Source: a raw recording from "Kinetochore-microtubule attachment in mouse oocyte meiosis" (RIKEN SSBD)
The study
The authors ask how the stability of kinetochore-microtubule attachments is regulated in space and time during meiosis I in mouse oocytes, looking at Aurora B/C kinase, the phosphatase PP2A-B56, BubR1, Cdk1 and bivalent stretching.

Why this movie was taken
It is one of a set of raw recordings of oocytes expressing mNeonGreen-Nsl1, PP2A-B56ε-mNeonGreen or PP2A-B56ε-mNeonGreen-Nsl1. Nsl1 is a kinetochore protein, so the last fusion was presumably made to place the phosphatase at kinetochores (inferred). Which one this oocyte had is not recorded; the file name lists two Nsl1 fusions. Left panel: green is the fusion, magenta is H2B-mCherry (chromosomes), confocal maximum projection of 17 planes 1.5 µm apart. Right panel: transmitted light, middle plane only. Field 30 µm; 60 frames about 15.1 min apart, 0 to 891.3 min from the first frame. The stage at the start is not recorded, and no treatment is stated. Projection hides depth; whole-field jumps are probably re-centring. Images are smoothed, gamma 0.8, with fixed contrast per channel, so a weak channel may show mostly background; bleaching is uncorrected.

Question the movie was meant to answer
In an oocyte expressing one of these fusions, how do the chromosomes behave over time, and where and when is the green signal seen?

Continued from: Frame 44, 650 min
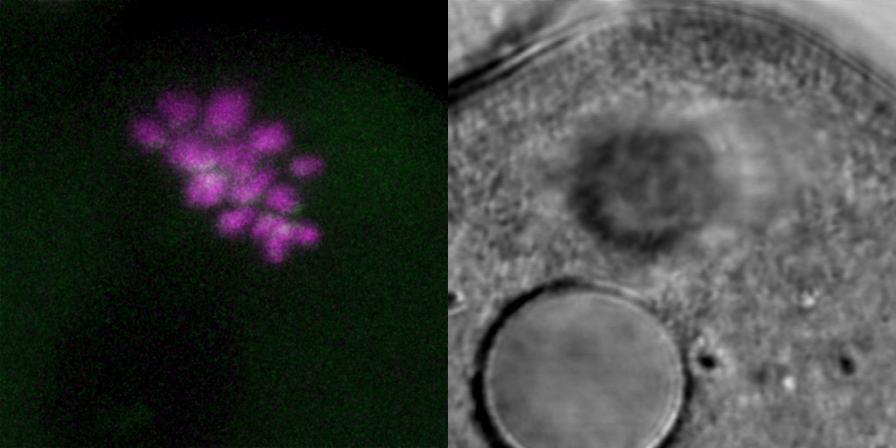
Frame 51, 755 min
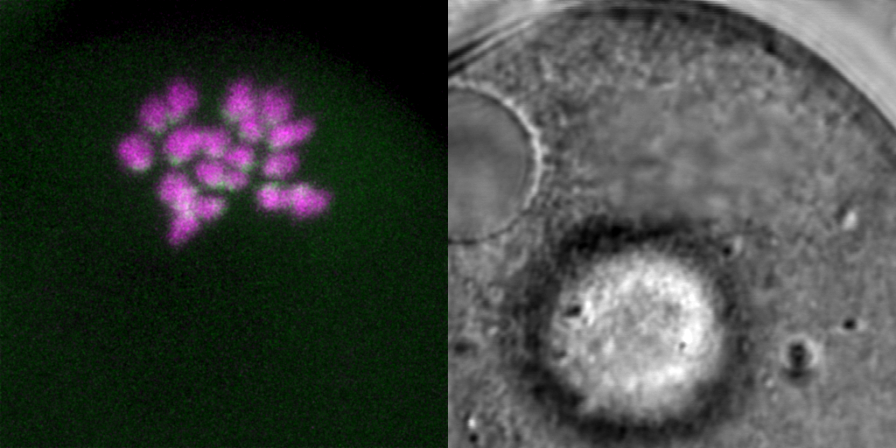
The oocyte stays in meiosis II, and its chromosomes may be nearer to a metaphase plate than earlier notes allowed, because the spindle is now probably being viewed nearly along its axis. The slanted band of 650 min splits unevenly at 665 min, rounds up by 680 min and stays about 11-12 µm across until 740 min. One large droplet drifts out of focus while its companion sharpens and clears the chromosomes, suggesting the oocyte or its contents are rolling. The uncovered granule-poor region is rounded, without clear striations.

Fusion foci become much brighter as the droplet clears. Better optics explain part of this, but H2B gains only about a quarter while the fusion's excess over chromatin doubles, so the chromosomes have probably gained fusion. Many foci lie on chromosome edges facing inward. Mouse chromosomes are telocentric, so this fits kinetochores held centrally with arms pointing outward, although chance overlap could contribute.

By 755 min the array loosens to about 14 µm, leaving a notch and a displaced pair, so some misalignment or renewed turning remains likely. Roughly 20 bodies, mostly 2-2.5 µm long, are compatible with a full set of dyads. No second separation is visible, as expected for metaphase II arrest.

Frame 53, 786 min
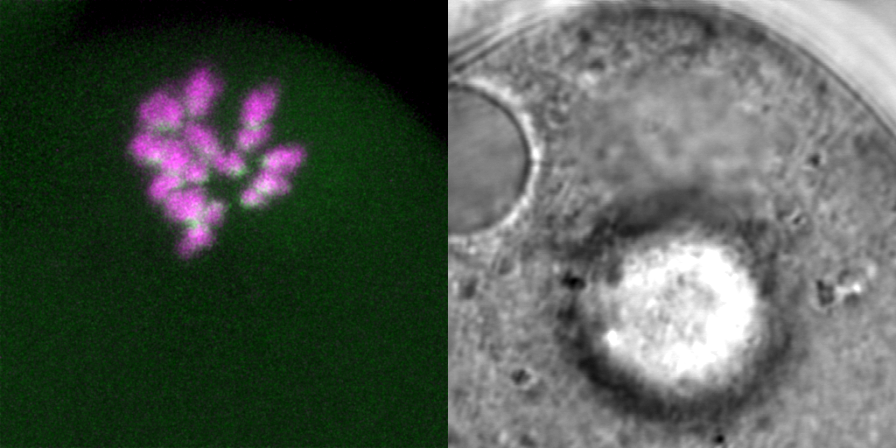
The oocyte remains in meiosis II, and its chromosomes now form an open rosette, strengthening the idea that the spindle is viewed nearly along its axis. The array tightens from about 14 to 12 µm across by 770 min, with no displaced pair clearly standing apart, then several bodies point outward from a chromosome-poor centre by 786 min. Fusion foci lie mostly at their inner ends, as expected for telocentric chromosomes whose kinetochores are held by central spindle microtubules while their arms extend outward. A spindle collapsed toward one pole could give a similar pattern, and this projection cannot exclude it.

The rosette is uneven: chromosomes crowd one side and leave wide gaps on the other, so they are still shifting or the spindle is turning slightly. The granule-poor region stays rounded without clear striations. Foci are about as distinct as before over a slightly higher diffuse signal, giving no clear sign of added recruitment. No sister separation is visible, consistent with continued arrest.

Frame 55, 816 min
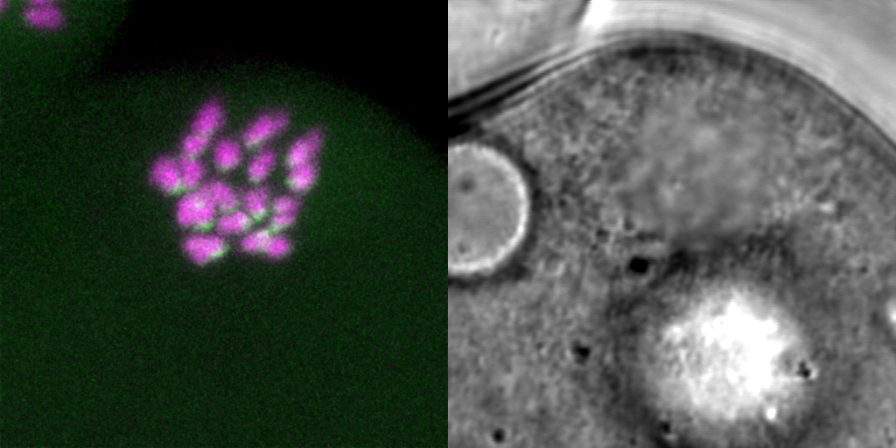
The oocyte keeps rearranging its meiosis II chromosomes, so the open rosette at 786 min was only a passing state. By 801 min several bodies occupy the formerly chromosome-poor centre while others still radiate around them, and one sits just outside on the side away from the cortex. By 816 min that one no longer stands apart, leaving an array about 11-12 µm across. Chromosomes may have moved inward as attachments adjust, but a slight spindle tilt could also shift them in projection. The droplets and polar body chromatin also change position or focus, so rolling probably contributes.

Most cortex-side chromosomes now point outward in a fan, while fusion foci cluster at inward-facing ends nearer the array's deeper half. This still fits telocentric kinetochores held within a spindle seen obliquely or end-on; the off-centre focus keeps a partly collapsed spindle possible. The granule-poor region remains rounded without clear striations. Foci have not clearly brightened, and no sister separation is visible, consistent with continued arrest.

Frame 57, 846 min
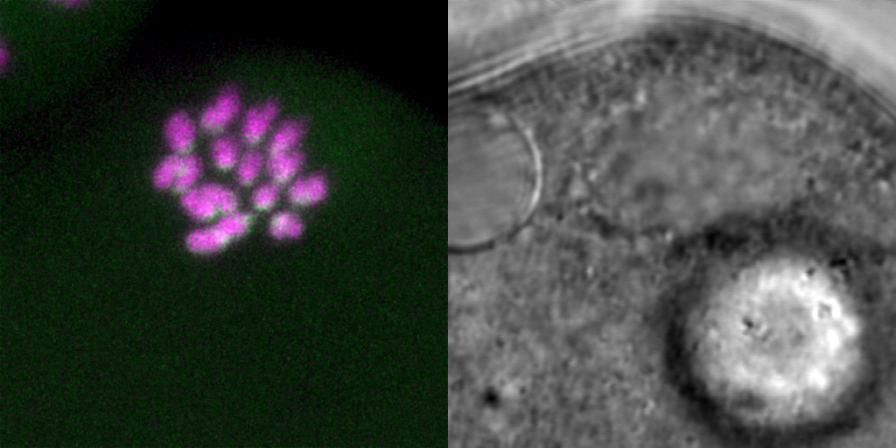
The oocyte remains in meiosis II, and its chromosomes return from a lopsided fan to a rounder, more evenly spaced rosette, so they keep rearranging without changing stage. The array first tapers away from the cortex at 831 min, with chromosomes crowded at its deeper end. By 846 min they have opened out, several looking shorter and rounder, yet the array is still about 11-12 µm across. This constant size suggests slight spindle tilting more than chromosome spreading, although individual dyads may also shift on dynamic microtubules.

Many fusion foci still face inward or toward neighbouring chromosomes, as expected for telocentric kinetochores held inside the spindle. Their crowding at the deeper side is less marked, which weakens the partly collapsed spindle explanation without excluding it.

The granule-poor region now looks broader, roughly oval beneath the cortex, but shows no clear striations to give the spindle axis. Foci have not clearly brightened, and no sister separation is visible, consistent with continued arrest.

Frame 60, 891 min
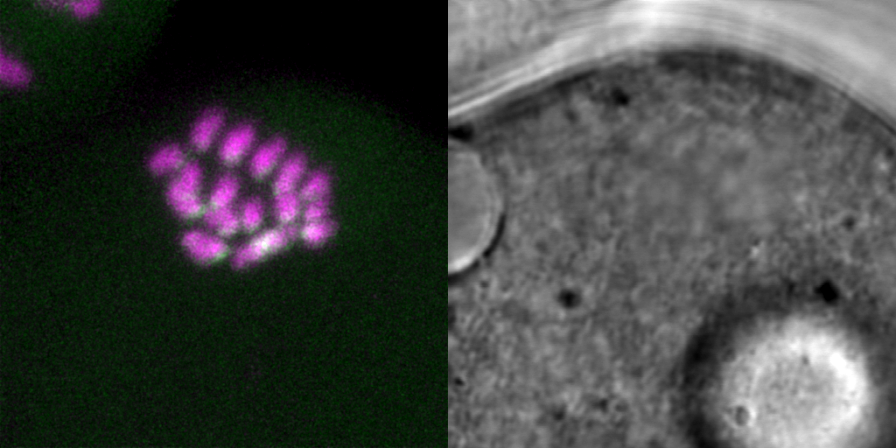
The oocyte ends the recording in meiosis II, consistent with metaphase II arrest, and its chromosomes now hold their places better than the earlier rearrangements suggested. From 861 min, the same cortex-side fan can be recognised, with one chromosome standing out toward the polar body. The fan turns slightly while the array stays about 11-13 µm across, so the chromosomes probably move largely together with the spindle. Two deep-side bodies separate modestly from their neighbours by 876 min, so local shifts or slight tilting continue.

Many fusion foci remain at inward-facing chromosome ends, still fitting telocentric kinetochores in a spindle viewed obliquely or end-on. One deep-side patch brightens at 891 min, but overlapping kinetochores could explain this single change. More condensed polar body chromatin comes into view as the granule-poor spindle region becomes less distinct, supporting continued rolling or a depth shift. No sister separation is visible; attachment stability and the fusion's effect remain unproven without a control.

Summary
The oocyte left prophase I and completed one meiotic division, apparently stopping before the second. Its germinal vesicle and nucleolus disassembled between 15 and 30 min, as expected when Cdk1 activity rises. Chromatin resolved into dispersed bivalents by 91 min, then formed a belt across a striated, granule-poor spindle region by 151 min. From 166 min, slender bivalents with opposed fusion foci suggested pulling from both poles. Yet their centres were spread over about 15 µm of the spindle axis at 196 min and still 10 µm at 347 min, so tension and alignment were out of step.

Anaphase I began between 347 and 363 min without a clean plate; by 393-408 min one compact set remained, with about half the earlier H2B signal. A polar body containing chromatin, clear by 619 min, confirmed the division. The retained chromosomes dispersed by 468 min, regathered, and formed changing bands and rosettes, steadier from about 846 to 891 min. No sister separation was visible, consistent with metaphase II arrest. Kinetochore-microtubule attachments presumably drove these movements, but microtubules were unlabelled.

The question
The movie answers partly. Chromosome behaviour is fairly clear: condensation and dispersal (30-91 min), stretching with incomplete alignment (166-347 min), anaphase I and a compact phase (347-423 min), then prolonged meiosis II rearrangement (438-891 min).

The fusion briefly filled the nucleus at 15 min, then became diffuse. Faint kinetochore-like foci emerged at about 60-91 min and marked most bivalents from 121 min. They brightened by about 60% between 196 and 257 min and stayed bright to 332 min, while a haze of fusion rose over the chromatin. Foci faded through anaphase, were lost in the noise at 393-408 min and returned by 423-438 min. In meiosis II the foci strengthened, and the fusion's excess over whole chromosomes rose about fivefold relative to H2B by about 800 min, with many foci at inward-facing chromosome ends (755-891 min). These are relative changes: projection, droplets, depth and uncorrected bleaching prevent absolute measurement. Without the fusion's identity or a labelled control, its effect on attachment stability remains unanswered.

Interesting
1. Anaphase I began about 5.5 h after germinal vesicle breakdown without a clean plate. In two other recordings of the set it came after about 6.3 and 7.5 h, also with some bivalents off the equator. In other work, the checkpoint of mouse oocytes tolerates misaligned bivalents (PMC3898714), so misalignment alone is not evidence for phosphatase action; stable attachments might still have hastened it. Confidence is high for the timing, low for the cause. Image Mad2, securin and microtubules at shorter intervals, comparing wild-type with phosphatase-dead fusions; count chromosomes afterwards.

2. The fusion spread from kinetochore foci to whole chromosomes, most strongly in meiosis II. H2B was as bright or brighter early, when this signal was almost absent, so leakage between channels is unlikely. In one sibling recording chromosomes showed little such rise during meiosis II. The fusion may bind centromeres or arms as well as kinetochores. Confidence is high for the rise, low for the mechanism. Identify the construct and co-image a centromere marker.

3. Meiosis II chromosomes formed rosettes with inward-facing fusion foci (786-891 min). This could be an end-on spindle holding telocentric kinetochores centrally, or a partly collapsed one; in other mouse eggs, prometaphase II chromosomes surround central microtubules (PMC6680117). Confidence is moderate for the arrangement, low for spindle shape. Three-dimensional imaging of tubulin, poles and a centromere marker would distinguish them.

4. Polar body chromatin stayed as separate condensed bodies, with fusion spots at 619 min, and condensed chromatin was still visible at 891 min. The polar body may retain Cdk1 activity, or its chromatin may simply fail to decondense. Confidence is high for the appearance, low for the mechanism. A Cdk1 sensor, with and without Cdk1 inhibition, could test this.

